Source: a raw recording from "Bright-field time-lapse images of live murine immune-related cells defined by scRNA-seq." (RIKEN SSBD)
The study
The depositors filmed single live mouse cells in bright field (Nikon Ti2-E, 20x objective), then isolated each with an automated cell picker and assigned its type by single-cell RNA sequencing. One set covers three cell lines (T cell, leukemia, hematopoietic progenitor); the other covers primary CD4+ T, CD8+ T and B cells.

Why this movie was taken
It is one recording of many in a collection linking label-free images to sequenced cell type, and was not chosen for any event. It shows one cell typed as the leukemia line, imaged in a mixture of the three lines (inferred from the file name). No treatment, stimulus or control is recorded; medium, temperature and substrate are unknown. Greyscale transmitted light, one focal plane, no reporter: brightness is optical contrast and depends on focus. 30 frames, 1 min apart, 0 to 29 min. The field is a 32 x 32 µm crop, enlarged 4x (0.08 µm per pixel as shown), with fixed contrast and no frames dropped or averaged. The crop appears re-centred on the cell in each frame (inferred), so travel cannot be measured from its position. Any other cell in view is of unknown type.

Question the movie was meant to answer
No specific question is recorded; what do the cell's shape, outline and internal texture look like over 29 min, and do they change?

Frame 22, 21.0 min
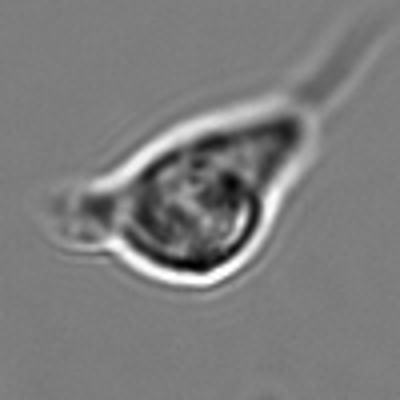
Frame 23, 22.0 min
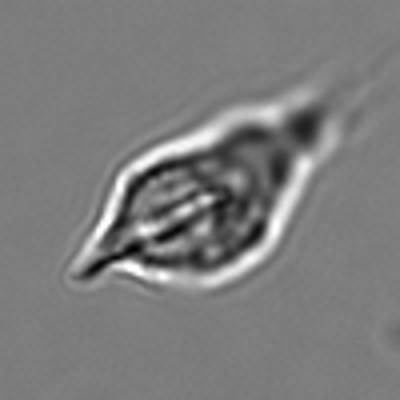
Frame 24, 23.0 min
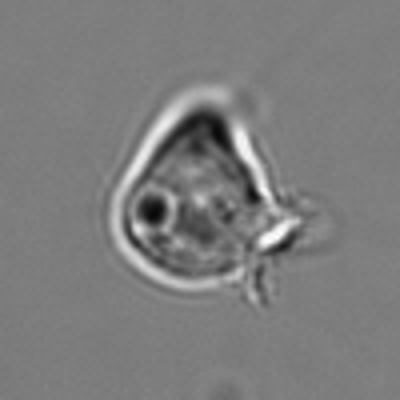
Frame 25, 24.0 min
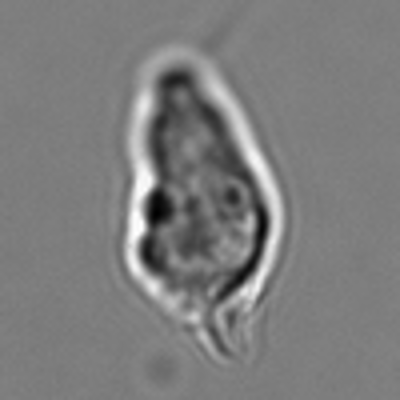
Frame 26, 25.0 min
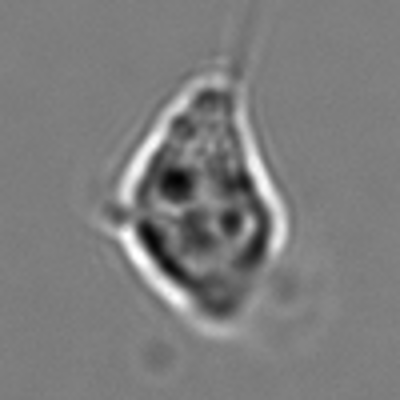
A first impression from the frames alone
The cell may be on a leash: strand directions converge on about one dish point while the cell passes to either side of it. Shown: using the blurred particle and then the sphere as dish landmarks, I re-read positions roughly from the contact sheet. The strand swings through about 100 degrees between 22 and 28 min, yet its lines at 21-28 min cross within a few µm of one place. The tail apex lies about 18 µm from that place at 22 min, only about 6-7 µm at 25 min, and about 17 µm at both 27 and 28 min. The near-constant distance from 27 to 28 min, while the body moves almost 10 µm, would explain the broadside motion the notes left open: the cell moves along an arc around its anchor. Inference: one attachment limits exploration to a small circle, helping make about 170 µm of path yield about 35 µm net. Caveat: at 21 min the strand seems to run past the crossing point, so this may be a kink or secondary contact, or my readings may be off. Migrating leukocytes are known to form retraction fibres; the leash geometry here is my reading.

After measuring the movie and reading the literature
Crawling cell's tail keeps pointing at one spot
In one crawling mouse leukemia cell the thin tail kept pointing at about the same spot on the dish for eight minutes while the cell moved to either side of it, but whether the tail was stuck there or simply dragged cannot be told.

What is seen: in one leukemia cell, over nine of nine frames from 21 to 29 min, the thin tail strand points at about one spot on the dish while the cell passes to either side. What is not established: that the tail is stuck there. The tests that could have shown this came out neutral or against.

The crop follows the cell, so I rebuilt dish coordinates from background texture and checked them on a particle and a sphere, which stay put to about half a micrometre apart from one clipped reading. The strand swings by about 105 degrees, yet its lines pass within about 1 µm rms of one spot; shuffled directions give about 5 µm. The frame at 29 min, outside the original claim, agrees within 0.5 µm. The equal distances at 27 and 28 min are also there, at 14 µm rather than 17. The spot is approximate: residuals change sign with time and reach 1.5-2.8 µm.

Three tests bear on a leash. First, a dragged free tail of about 9.5 µm fits the strand directions better than a fixed anchor, with leave-one-out errors of 6-9 against 10-13 degrees. Its predicted tip falls at or beyond the crop edge, so its absence cannot be checked. Second, a leash suggests movement out from and back to the spot. Three of eight steps are nearly straight in or out, and both outward excursions end 28 µm away, but over all eight steps the motion is no more radial than random directions would give (p 0.33). Third, a strand fixed at the spot should end there; at 21 and 23 min it continues past it. In the leash's favour, the spot matches the tail base at 20 min on ground the cell had covered, and a limp dragged tail should not let the cell retreat along it. I put attachment at about 45% and a dragged tail at about 40%.

The broader claim, that one attachment explains the low net travel of the movie, fails: at 6-11 min the strand points elsewhere.

It did not repeat. Of five other movies, one has a swinging strand without demonstrable convergence (p 0.23), one has an unmeasured faint strand, and three have none.

The record does not mention it and no paper was found. The nearest work opened describes anchored, elongating rears in neutrophils with impaired contraction. New here is only the strand geometry in one untreated cell. The uncropped recording, showing the far end of the strand, would decide the matter.

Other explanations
1. Free tail dragged behind the cell (about 40%). Fits the angles better than an anchor. Its predicted tips at 9-10 µm length fall at or just beyond the crop edge at 21-29 min, so the strand leaving the crop does not exclude it. Against: length was tuned (6, 12 or 15 µm fit much worse), and in the model the cell pushes the tip backward like a stiff rod at 22-23 and 28-29 min, which a limp tail would not do. 2. Strand only extends the body axis, and the axis pivots for other reasons (about 10%). Axis predicts strand angle to 13 deg and axis lines meet nearby with rms 1.24 µm; permuting the strand-minus-axis residual gives only p 0.02-0.06. 3. Longer fibre anchored elsewhere, touching or kinked near the point: a variant of the leash, not separable. 4. Tail simply trailing the last step: rejected, 93 deg error. 5. Registration, crop or reading artefact (about 5%): see tried_and_rejected. The straight returns could be ordinary self-driven reversals under any of these.

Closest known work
Nearest: PMC3808352 (passages opened). Filamin-A-null neutrophils fail to retract the uropod; its Discussion says that in myosin light chain kinase-inhibited neutrophils a thin membrane region at the uropod stays tightly anchored to the substratum and elongates as the cell extends a new front. Same: thin stretched rear in a crawling leukocyte. Differs: perturbed cells under chemoattractant, anchoring stated, no pivot geometry in the passages read. Left as new: only the measured crossing of strand lines in one untreated leukemia cell. PMC4928115 (passages opened): rolling neutrophil tethers of 2-30 µm bear load; breaking one gives a microjump, and the cell is said to pivot when an off-centre tether takes the load. Differs: P-selectin, under flow. PMC4848558 (passages opened): Rho and tail retraction in monocytes and macrophages; no pivot in the passages read. PMC10431918, PMC13694715 (abstracts only): uropod detachment of extravasating leukocytes. PMC6414652 (abstract only): recoil of stretched matrix, not of the cell's tail.

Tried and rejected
Artefact check: crop re-centring would create false motion, but was undone with background and checked on two landmarks. No projection or averaging was applied and all 30 frames are present; enlargement cannot make lines converge. The 32 µm crop does hide the strand's far end, the main limit, and 1 min sampling hides the path between frames. Defocus may displace the apparent strand.
Rejected or corrected: automatic trace failed at 23 min (rms 6 px), replaced by template fit. Frames 0-4 min clipped on the first canvas, redone. My first report took the straight runs as support for a leash; the all-step test does not bear that out. I also first used the strand reaching the crop edge at 21 min against a free tail; the predicted tip lies there too. Automatic detection in plate14_10 locked on cell edges in many frames; lines used were hand-chosen. Its lines at 26 and 29 min pass 2.3 and 0.9 µm from an earlier tail-knob site, only a hint.
Whole-movie confinement: path 178 and net 35 µm reproduced, but plate14_10 gives 139 and 36 µm. At 6-11 min the strand points elsewhere, with the later point 21-24 µm behind its base. Tethered against untethered mean-squared displacement was not run: too few cells.

